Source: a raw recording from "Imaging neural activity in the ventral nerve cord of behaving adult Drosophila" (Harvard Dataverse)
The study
The authors open the dorsal thorax of adult flies so that nerve cord neurons can be imaged by two-photon microscopy while the legs move on a spherical treadmill. They record pan-neuronal populations and sparse ascending or descending neurons.

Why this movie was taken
It is one whole trial from the MDN collection, not picked for its content. Earlier work showed that artificially activating MDNs makes flies walk backwards; their native activity was unknown. Left: x-z cross-section of the neck connective (vertical is depth, scale unknown; 0.123 µm/px horizontally). Spots may be MDN or other axons; they are not individually identified, and the fly's left/right is unrecorded. Cyan: GCaMP6s (calcium); red: tdTomato (activity-independent); white: both. Shifts or changes shared by both colours suggest tissue motion, which is not corrected. Each frame averages 2 scans, smoothed, fixed contrast. Right: simultaneous infrared side view, one snapshot per frame; computed yellow marks moving pixels. Steps and walking direction are not resolved. The panel is black where video is missing (video covers 0.8-245.4 s). 300 frames, 0.821 s apart. No air puff detected.

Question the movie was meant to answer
Does calcium in these axons change during spontaneous behaviour, and how does any change relate in time to the fly's movements?

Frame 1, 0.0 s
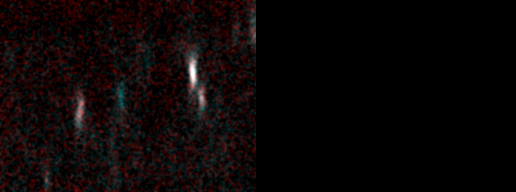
The neck connective carries descending axons from the fly's brain to the ventral nerve cord, where leg motor circuits lie. Moonwalker neurons are a small set of such cells: in earlier work, two per brain hemisphere sent axons to the leg neuropils, and activating them made flies walk backwards. When a descending neuron fires, its spikes open voltage-gated calcium channels; calcium binds GCaMP6s and raises its fluorescence, which then takes a second or more to fade. tdTomato, which ignores calcium, reports how much axon lies in the imaging plane. The trial therefore asks whether GCaMP6s rises relative to tdTomato around spontaneous movements.

At this moment a few labelled axons are cut across, stretched in depth mainly by the optics. One strongly labelled axon carries both markers, with a weaker neighbour just beneath it. Across the connective, another profile is relatively richer in tdTomato, while a faint one between them shows mostly GCaMP6s. These differences could reflect expression or resting calcium as easily as firing, so one frame gives only a starting level. The bright axon need not be active, and none can yet be named an MDN. The behaviour video has not begun, so whether the fly is resting or moving is unknown.

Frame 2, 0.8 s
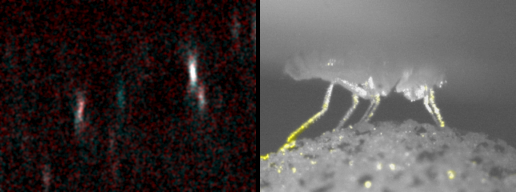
The fly is standing almost still as the video opens, so the calcium level seen now belongs to a resting animal rather than a walking one. Motion marks cover about one percent or less of the leg region and of the treadmill. They cluster on the far part of the trailing hind leg, with lighter marks on the middle and front legs, and the ball's surface is not smeared. At most a planted hind foot is creeping; no leg is lifted and stepping.

In the connective, the bright axon and its neighbour keep both GCaMP6s and tdTomato, in nearly equal balance. The profile across from them is slightly richer in tdTomato, and the faint GCaMP6s-dominated one is no brighter, all within frame-to-frame noise. The balance between markers also depends on how strongly each is expressed, so it cannot yet say whether the axons are silent or firing steadily at rest; only a change with behaviour can show that. What the fly did before the video began is unknown, so some of this calcium could be left over from earlier activity.

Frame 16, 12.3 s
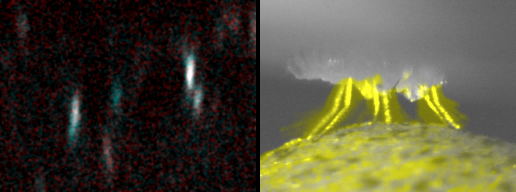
The labelled axons gain calcium while the fly is still standing, before it breaks into vigorous movement at 12.3 s. GCaMP6s relative to tdTomato climbs steadily in the axon opposite the bright one, from about 0.7 at the start to 1.3 by 10.7 s, and slightly in the bright axon and its neighbour, while tdTomato holds constant and the profiles barely move. The level at 12.3 s continues this slow climb, with no sharp step at movement onset, so these axons were probably firing at rest and increasingly so.

The fly is not perfectly still. The legs keep one stance, but the ball's surface creeps toward the front legs under the planted feet and a hind foot is drawn in with it, a very slow backward shift of the body. In MDN-driven backward walking the hind legs pull the body back by flexing (PMC7710706), so weak activation could contribute, although passive relaxation of posture would look the same. At 11.5 s a hind leg lifts and swings rearward with the ball nearly stationary. By 12.3 s all visible legs move and the ball smears; the direction of this burst is unresolved. A deeper axon appears in both markers as the tissue shifts.

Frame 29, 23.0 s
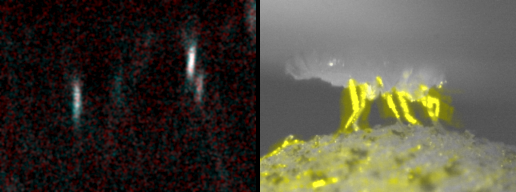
The two most strongly labelled axons, on opposite sides of the connective, lose calcium and regain it together while the fly keeps moving, so their activity does not simply report that the legs are active. Both turn tdTomato-rich by 15.6 s, as expected if firing drops and GCaMP6s fades over a second or two, and stay so through 19.7 s. GCaMP6s has returned in both by 21.3 s and persists now. Because the profiles at 19.7 s and now have similar positions and shapes, tissue motion is unlikely to explain the reversal.

The fly clearly turns the ball early in this interval; ball motion then weakens, a front leg reaches out around 21.3 s, and the hind legs are now drawn in beneath the body. The second calcium rise therefore accompanies a change in leg action rather than movement onset. Shared brain input could synchronise the two axons, perhaps as a bilateral pair, but neither their identity nor backward walking is established.

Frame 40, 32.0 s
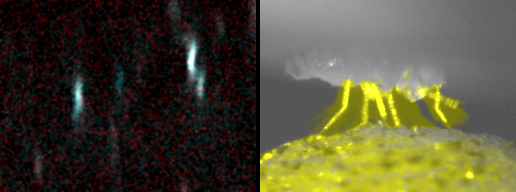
The two main axons and the bright axon's neighbour dip only partly in calcium and then rise together to their highest level so far, and the rise starts around a near-stop. At 24.6 s, with the ball streaking, their GCaMP6s drops by about a third, but stays well above the low reached during the walking at 18 s. It wavers until the fly nearly stops at 27.9 s, climbs by 28.7 s as small leg movements resume, and peaks in all three at 29.5-30.4 s. It is still high now. The ball's surface has no net displacement between 27.9 and 28.7 s, so the rise begins before the ball turns strongly again.

The axons hold similar positions from 28.7 s, so tissue motion cannot easily explain this rise, though it distorts the profiles at 26.3-27.1 s. Between those two frames the ball's surface marks shift toward the front legs, so the fly moved backward then, at intermediate and not rising calcium. Through this stretch the hind legs sweep less far behind the body than in the walking at 14-19 s. Shared drive is probably recruited during slow, halting stepping. Some of it is backward, but the direction at the calcium peak is unresolved, so a link to reversal is possible rather than shown.

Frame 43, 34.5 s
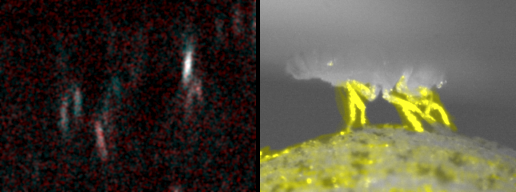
Calcium is falling in all three axons from the episode that peaked at 29.5-30.4 s, while the fly keeps moving its legs. By 33.7 s the bright axon's neighbour and the opposite axon have each lost about half of their rise. The opposite axon still looks GCaMP6s-rich only because it started higher, so this is one shared decline rather than earlier silencing of the neighbour. The bright axon appears to fall more slowly, but its signal reaches the display limit, which flattens its peak.

The opposite axon's sudden dimming at 34.5 s is not good evidence of silencing: it appears as two weak profiles in both markers, probably one axon displaced between averaged scans, while a nearby tdTomato-rich profile brightens.

Between 32.8 and 33.7 s the ball's surface marks shift toward the hind legs, as when a fly walks forward, so raised calcium here does not require backward stepping at that moment. Some of it may nevertheless be left over, since GCaMP6s fades slowly. A front leg reaches outward at 33.7 s, and the hind legs are drawn in now. Falling drive during a return to forward walking would fit MDNs, though slow decay hides when firing stopped.

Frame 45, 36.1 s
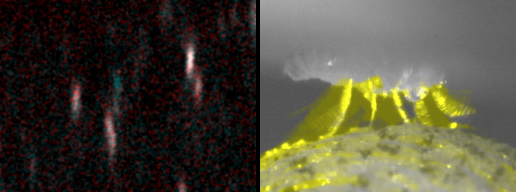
Calcium keeps falling in both main axons and the neighbour as the fly returns to vigorous stepping, but it has not yet reached the lowest level seen during walking at 18 s. The opposite axon is a single profile again by 35.3 s, which supports displacement rather than silencing as the cause of its dimming at 34.5 s. It then still carries both markers, but is tdTomato-rich now. The bright axon and its neighbour shift the same way. The main axons hold nearly the same positions across these last two frames, so tissue motion is an unlikely cause. The neighbour's slightly fuller GCaMP6s at 35.3 s is too brief to call a response.

Ball motion is weak at 35.3 s, then the surface streaks as a hind leg sweeps out behind the body and the front legs blur. The decline was under way before this burst, so firing probably dropped first and GCaMP6s is still clearing. That makes this a poor test of whether walking can run without these axons; longer stepping at a settled low level would be needed. Other descending neurons could drive the stepping. Forward walking would fit quietening MDNs, but direction and identity remain unresolved at this moment.

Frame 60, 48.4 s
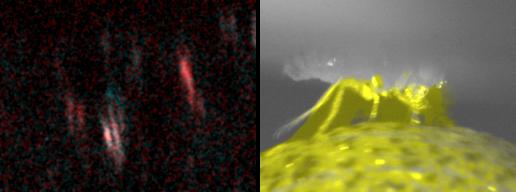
The fly keeps walking through repeated bouts while calcium in the two main axons and the bright axon's neighbour falls to a low level, interrupted by one small joint rise as the ball slows. The decline from the 30 s episode continues until 41.9 s. All three axons then gain a little GCaMP6s at 42.7-44.3 s and lose it again, ending now at their lowest level so far, with the bright axon almost purely tdTomato. Its tdTomato persists, so the axon is still in the plane. The opposite axon doubles at 42.7 s and again now but is single in between, which fits displacement, yet it shares the small rise while single.

A deeper axon between them brightens in both markers at an unchanged balance. More of it probably enters the plane, and it shows that the method can see both markers move without a calcium change.

The ball streaks at 37.8-40.2 s, slows around 42.7-44.3 s as the legs keep changing position, then streaks again. Weak shared input may therefore return whenever walking slackens, though this is one small event. Other descending neurons or local leg circuits probably sustain the walking. Forward locomotion with quiet MDNs would fit, but direction and identity remain unresolved.

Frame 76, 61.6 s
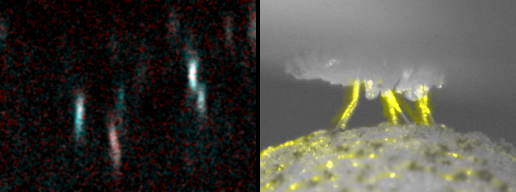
The two main axons on opposite sides of the connective, along with the bright axon's neighbour, end their long quiet stretch with a joint calcium rise as the fly brakes. Through 59.9 s all three stay tdTomato-rich while the legs keep changing position and the ball streaks. That extends walking with little calcium here to about 23 s. At 60.7 s ball motion drops by about half and GCaMP6s already shows a small gain in all three. By 61.6 s GCaMP6s is roughly four times its walking level, at nearly unchanged positions, while the deeper axon between them stays tdTomato-rich. Tissue motion or a general brightening would not produce this selective pattern, so these axons have probably fired together, on shared brain input or through coupling between them.

At 61.6 s the ball is still turning weakly and the legs, spread wide at 60.7 s, are drawn beneath the body. The rise therefore accompanies braking and precedes full standstill, and cannot be a mere consequence of having stopped. Slowing and calcium begin in the same sample, so which came first is unclear. The input may help stop walking or reverse it; the direction of this last movement is not yet resolved.

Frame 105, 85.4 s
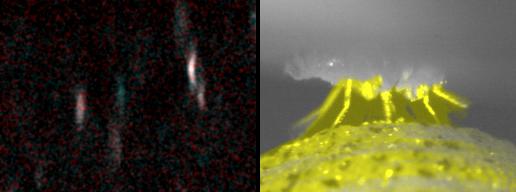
Calcium climbs to a plateau as the fly comes to a complete stop, then drains slowly while it stands, so this episode cannot simply reflect ongoing stepping. The ball turns slightly toward the front legs between 61.6 and 62.4 s and creeps the same way until about 65 s. At 64.0 s a hind leg lifts and is set down farther back. This is a small backward shift of the body during the rise, as a brief, weak reversal would give. GCaMP6s reaches its plateau by 63.2 s in both main axons and the bright axon's neighbour. It holds until about 73 s with the legs and ball motionless from 66 s, so any reversal cannot account for its persistence.

From 73 s GCaMP6s falls with a time constant near 10 s. A fall this slow exceeds typical GCaMP6s decay, so firing probably tapered off. The deeper axon loses both markers together, so the response is selective. When walking resumes at 84.5 s, with the ball turning toward the hind legs as in forward walking, calcium has lost most of its rise but is still over twice the level at 48-59 s, and it has changed little by 85.4 s. Early rest also had calcium well above that walking level, but only half this plateau, so stillness goes with raised but variable activity.

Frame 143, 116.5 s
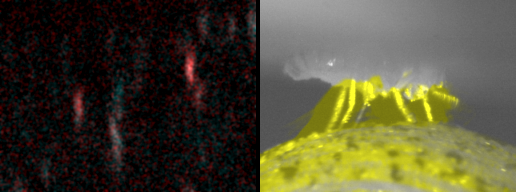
Calcium drops quickly once the fly walks, then stays low over about 31 s of walking apart from two modest joint rises. The two main axons and the bright axon's neighbour were still near balance at 85.4 s and are fully tdTomato-rich by 90.3 s, a fall with a time constant of one to two seconds. That is several times faster than during standing and close to GCaMP6s decay, as expected if the remaining firing was cut off as walking began. The bright axon also splits and dims at 90.3 s, which fits displacement, but all three change together.

GCaMP6s then rises to about twice the walking level in all three at 96-103 s, peaking near 98.5-99.3 s, and again at 109-115 s, peaking near 110 s. Each lasts several seconds, too long to be noise. The ball is at its slowest for this interval at 110.0 s but turns strongly at the first peak, so slowing alone does not predict them. The deeper axon between them strengthens in both markers, probably because more of it enters the plane.

Other descending neurons or local leg circuits probably sustain this walking. Forward locomotion would fit quiet MDNs, with the small events marking turns, brief reversals or hesitations, but direction is unresolved here.

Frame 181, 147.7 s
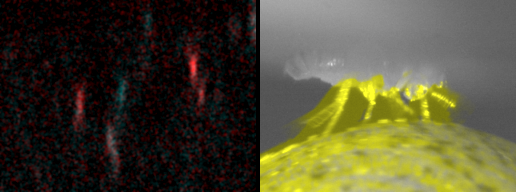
The fly keeps walking, or at least turning the ball, at every moment sampled for another 31 s, and the two main axons and the bright axon's neighbour stay low in calcium throughout. All three remain tdTomato-rich, with no GCaMP6s recovery even as small as those at 101.0 and 111.6 s. The legs return to similar arrangements at 116.5 and 137.1 s, and again at 121.5 and 142.8 s, as expected if leg circuits in the nerve cord cycle through repeated steps.

The faint GCaMP6s-dominated profile between the main axons persists, and the deeper axon keeps both markers, so GCaMP6s is still detectable in this plane and the main axons' low signal is probably real. That profile's steady excess could reflect expression rather than firing. The axons broaden and dim together at 142.8 s, which fits tissue motion.

Sustained walking therefore needs no sustained calcium elevation here. Quiet MDNs during forward locomotion would fit, but direction remains unresolved and brief events could fall between samples.

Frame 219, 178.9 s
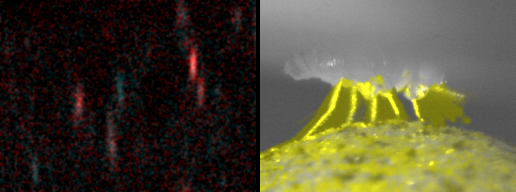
The two main axons and the bright axon's neighbour interrupt their long quiet stretch with a joint calcium rise lasting about eight seconds, then go quiet again as the fly continues to move. GCaMP6s starts to gain in the bright axon at 149.4 s and in all three by 150.2 s. It peaks at 152.7-153.5 s, when the bright axon is near balance and the others gain less. The faint GCaMP6s-rich profile does not brighten with them, so joint firing is more likely than tissue motion. The rise fades by 157.6 s, a small second rise follows near 159 s, and all three are tdTomato-rich by 163.3 s. The peak is far smaller than during the standing episode.

The ball still turns strongly as calcium starts to rise and slackens only at 151.8 s, so calcium precedes this slowing rather than following it. But the ball slows as much at 165.8 s with calcium low, so slowing alone does not predict activity. The ball's surface probably moves toward the hind legs at 170.7 s, as in forward walking, with the axons quiet, which would suit MDNs. Whether the fly turned or reversed near 152 s is unresolved. The deeper axon strengthens later and then fades in both markers, probably by displacement.

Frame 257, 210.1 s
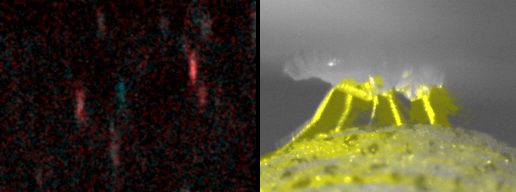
The fly keeps moving its legs at every moment sampled for another 31 s, while the two main axons and the bright axon's neighbour show no joint calcium rise comparable to that near 153 s. They stay tdTomato-rich, extending the quiet stretch since 163.3 s to about 47 s. The opposite axon alone makes a small exception. Its GCaMP6s gains at 204.4-206.0 s, several times the sampling noise but far below the earlier episodes, with at most a hint in the bright axon and none in the neighbour. If real, it suggests that the two sides can be driven unequally; in other work, activating MDNs on one side made flies turn while backing (PMC13001486). One small event cannot show a turn here.

The ball streaks strongly at 194.5 and 205.2 s but moves weakly at 188.0 and 199.4 s, with the axons quiet at both slow moments. This further weakens slowing by itself as the trigger; a fuller stop or a change of direction remains possible. Leg circuits and other descending neurons probably maintain the stepping. Quiet MDNs during forward walking would fit, but direction is unresolved.

The deeper axon fades in both markers, and shallow profiles come and go, probably by tissue displacement.

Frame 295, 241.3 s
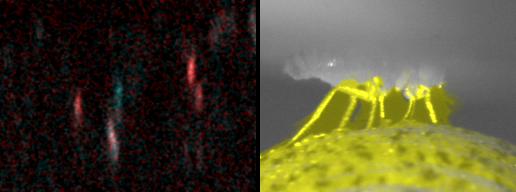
The fly is still moving its legs and turning the ball at every moment sampled, and the two main axons and the bright axon's neighbour stay tdTomato-rich at nearly unchanged positions. This extends the stretch without a clear calcium rise since 163.3 s to about 78 s. The legs, drawn together at 220.8-236.4 s, are now spread much as at 215.0 s, as expected from repeated stepping. Leg circuits under other descending neurons could sustain this. Quiet MDNs during forward walking would fit, but direction is unresolved and samples about 5 s apart could miss brief events.

The deeper axon is the exception: it brightens at 215.0 s, weakens, then strengthens from 230.6 s until now. Because tdTomato rises along with GCaMP6s, more of this axon probably lies in the plane, by local shift or tilt since the main axons hold steady. A smaller calcium rise on top cannot be excluded, but the signal tracks no obvious change in leg action.

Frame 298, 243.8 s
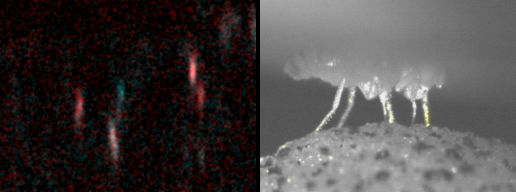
The fly brakes and stops, and the bright axon begins to gain calcium as it does so. The legs step and the ball turns through 242.1 s; ball motion halves by 242.9 s, when a front leg is still swinging, and by 243.8 s the legs and ball are still. Between those last two frames the ball's surface marks shift slightly toward the hind legs, so the final movement was forward. GCaMP6s in the bright axon edges up at 242.9 s and is clearly above its walking level by 243.8 s, several times the sampling noise, with tdTomato and position unchanged. The neighbour and the opposite axon show at most a trace.

Calcium therefore starts to rise within about one sample of this stop, as it did near 61 s, but far more weakly. That earlier stop ended with a strong rise before the fly was fully still, so stopping does not set a fixed level of activity. Here the rise is too small and too early to judge, because GCaMP6s takes a fraction of a second to respond and the fly has been still for less than a second. Because this stop ended in forward movement, a preceding reversal is not needed for these axons to begin to respond. Leg circuits may halt because walking drive is withdrawn, with this input secondary.

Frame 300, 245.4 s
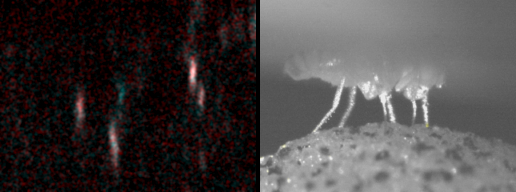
Calcium is now rising in the two main axons and the bright axon's neighbour while the fly stands after its stop. The gain that began in the bright axon by 243.8 s is joined by the other two at 244.6 s and is larger in all three now, at roughly twice the level of the preceding walk. All three keep nearly the same positions, their tdTomato is steady, and the faint GCaMP6s-rich profile between the main axons does not brighten, so tissue motion is an unlikely cause.

The ball's surface marks stay put; the fly only shifts its hind and middle feet slightly by 244.6 s. The rise therefore starts with the stop and grows through the first two seconds of standing, a lag that slow GCaMP6s kinetics could partly explain. No backward movement accompanies it, so backward stepping is not needed to explain it. Shared input, or coupling between these axons, may accompany standing or posture adjustment, or may be released as walking ends. At this point the rise is much weaker than it was a second or two into the stop at 61-63 s, but it has not levelled off when the recording ends, so its final size is unknown.

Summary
Descending axons carry brain commands through the neck to leg circuits in the nerve cord; GCaMP6s against tdTomato suggests when they fire. Here two main axons on opposite sides of the connective, plus a neighbour of one, mostly changed together, while a faint GCaMP6s-rich profile and a deeper axon did not follow them. The fly stood nearly still until 10.7 s, with calcium well above its later walking level and slowly climbing. Calcium fell within seconds once walking began at 12.3 s, recovered at 21-23 s, and rose again from 28.7 s around a near-stop, peaking near 30 s. It dropped to a low level during walking by about 40 s, with a small rise at 42.7-44.3 s. The strongest episode began at 60.7-61.6 s as the fly braked, held a plateau at 63-73 s while it stood, and drained slowly. Walking resumed at 84.5 s and calcium then fell quickly. It was low during the next 160 s of walking, apart from modest joint rises near 99, 110 and 153 s. As the fly stopped near 243 s it began to rise again.

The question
Partly answered. Calcium in these axons does change during spontaneous behaviour: GCaMP6s varies severalfold against tdTomato at nearly fixed positions, which tissue motion cannot easily explain. Its main relation to movement is inverse. It was about three times higher in early rest, and six times higher in the 62-84 s stand, than in sustained walking. It rose within about a second of both mid-trial stops and fell after both walking onsets. The relation is not one-to-one: calcium was high at 29-32 s with the ball moving, and slowing at 166, 188 and 199 s brought no rise. In two earlier trials of this fly, calcium also rose at every mid-trial stop, once only weakly, but was low through most of one 27 s rest, so stillness alone is not sufficient. Direction is readable only where the ball moved little. It turned slightly as in backward movement during early rest, at 26-27 s and at 61.6-65 s, with calcium raised, but as in forward movement at 33 s with calcium raised and at the final stop as calcium began to rise. Backward walking is therefore neither shown nor excluded as the trigger, and MDN identity is unconfirmed.

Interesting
First, axons on opposite sides rose and fell together, at every large event. In other work, MDNs are coupled by gap junctions and fire synchronously (PMC13001486), so coupling as well as shared brain input could explain this. I am confident of the co-variation, not the cause. Trace each axon to its cell body, then record both sides while blocking the coupling or silencing candidate inputs.

Second, these axons are more active at rest than in walking. In a broad survey most recorded descending neurons encoded walking and very few encoded resting (PMC9605690), so this would be an unusual pattern. Calcium drained about tenfold over-second timescales while the fly stood (time constant near 10 s) but within one to two seconds once it walked, as if walking, or the command for it, shut off remaining firing. Confidence is moderate, from one long stand. Electrical recording with measured ball rotation would test this.

Third, the strongest rise came with a small backward shift of the ball and one hind leg set down farther back, yet calcium outlasted both by many seconds. MDN activity might arrest forward walking and bias posture backward without full backward walking. Confidence is low: the shift is small, passive relaxation could cause it, and the final stop rose without it. Compare many stops with ball rotation recorded, and silence these neurons optogenetically during them.

